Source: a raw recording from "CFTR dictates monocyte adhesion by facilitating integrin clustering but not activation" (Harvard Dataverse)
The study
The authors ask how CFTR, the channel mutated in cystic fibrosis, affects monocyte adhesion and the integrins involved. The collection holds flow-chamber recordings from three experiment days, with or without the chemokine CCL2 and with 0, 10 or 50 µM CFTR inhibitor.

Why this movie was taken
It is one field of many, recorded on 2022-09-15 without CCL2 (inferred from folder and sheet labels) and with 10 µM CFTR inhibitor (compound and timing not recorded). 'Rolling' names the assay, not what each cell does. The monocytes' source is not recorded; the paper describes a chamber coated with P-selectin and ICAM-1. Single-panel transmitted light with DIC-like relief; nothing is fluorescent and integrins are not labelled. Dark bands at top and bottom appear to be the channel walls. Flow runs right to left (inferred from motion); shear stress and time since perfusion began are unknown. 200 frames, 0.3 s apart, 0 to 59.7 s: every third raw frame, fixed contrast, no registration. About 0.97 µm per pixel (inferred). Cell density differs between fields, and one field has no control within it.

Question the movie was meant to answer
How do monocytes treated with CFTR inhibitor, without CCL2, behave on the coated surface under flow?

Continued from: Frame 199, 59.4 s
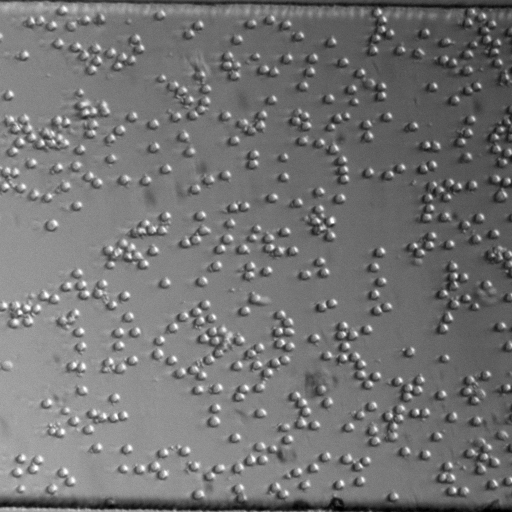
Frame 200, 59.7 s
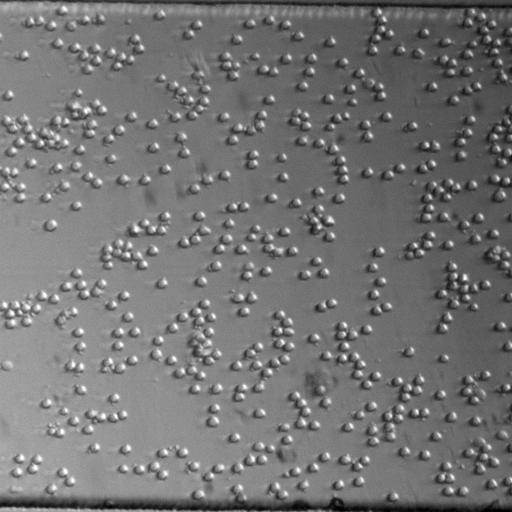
The dense monocyte cluster nearer one side wall slips again within this last 0.3 s, so its near-stall was only another pause. Most of its cells shift roughly 10-15 µm downstream, near 40-50 µm/s, and end in a smaller, partly blurred stack against slower neighbours, while cells along its edge scarcely move. Out-of-focus cells riding its upstream end just before the slip probably added drag until floor-level P-selectin bonds failed together. A push from those cells as they tumbled forward is also possible.

Elsewhere, a blurred cell that had reached a slow roller just downstream of mid-channel has given way to two focused cells side by side, and near the upstream end a blurred cell disappears as a small group seems to gain one, consistent with capture.

Rolling cells mostly shift less than about 1.5 µm, as expected for slow rolling; 0.3 s is too short to test arrest, so integrin involvement and any CFTR inhibitor effect remain unresolved.

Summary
Monocytes on a surface described as coated with P-selectin and ICAM-1 balance drag against short-lived bonds. PSGL-1–P-selectin bonds probably support rolling, and activated β2 integrins can produce arrest. At 0.0 s a few hundred round cells were already captured, crowded toward the upstream end and one side wall. By 5.7 s, displacements showed mostly slow rolling; through the minute, isolated cells usually covered about 0.5–5 µm/s, typically 2 µm/s. More cells kept arriving, some in clumps.

Groups moved differently, by holding, slipping and flattening. A pile failed within about a second at 34.5–35.7 s and was swept off, leaving the slow rollers it had covered. Another packed behind slow rollers at 42.6 s, then broke loose at 43.8–44.4 s. A flattened layer slid again at 50.1–52.2 s after cells ran onto it. One dense cluster slipped even in the last 0.3 s. Shared load breaking selectin bonds, followed by re-formation, would explain this cycle, but contact and flow sheltering probably contribute. A few cells held still, without obvious spreading.

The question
Partly answered. In this field, monocytes given 10 µM inhibitor without CCL2 mainly roll, and they pile up, slip and are recaptured; about 10 cells at a time, some 3%, hold within 4 µm for 20 s. A mid-channel cell creeps about 4 µm by 19.2 s and 6 µm by 33.9 s, then occupies essentially the same place to 59.7 s. Five others stay within about 2 µm throughout, while one near a wall lets go after 55 s. Adhesion lasting tens of seconds is therefore possible without added CCL2, plausibly through basal β2 integrin, which P-selectin contact alone can activate locally in neutrophils (PMC9692129), but the receptor is unidentified. Two untreated fields from the same day, less densely covered, show similar rolling (medians about 1.6 and 2.2 µm/s). Two other 10 µM fields without CCL2 disagree with each other: one matches this field, whereas in the second about two thirds of tracked cells move slower than 0.5 µm/s. With that much spread between fields, and shear unknown, no effect can be assigned to CFTR inhibition.

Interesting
1. Piles release in bursts and are caught by slower cells (41.4–46.2 s, 49.8–55.8 s). Adhesion may depend on cells touching the floor versus cells adding drag. The behaviour is clear; the mechanism is moderately likely. Test by varying density and shear, using single-cell suspensions, and blocking PSGL-1 or L-selectin.

2. One visibly larger cell, followed from 0.0 to 59.7 s, rolls steadily at about 5.4 µm/s, near the fast end for isolated cells. Size alone is a poor explanation, because size and speed are uncorrelated across about 250 tracks of isolated cells here; it may have fewer bonds or be another subset or cell type. The tracking is sure, but this is one cell. Test with CD14/CD16 and PSGL-1 staining of tracked cells.

3. Small particles sit against some cells and clumps, such as the rough-edged isolated cell at 0.0 s. They could be platelets, which can carry P-selectin and bridge monocytes, or merely debris or blebs. Confidence is low. Test with CD41 and annexin V staining, platelet depletion and P-selectin blockade.

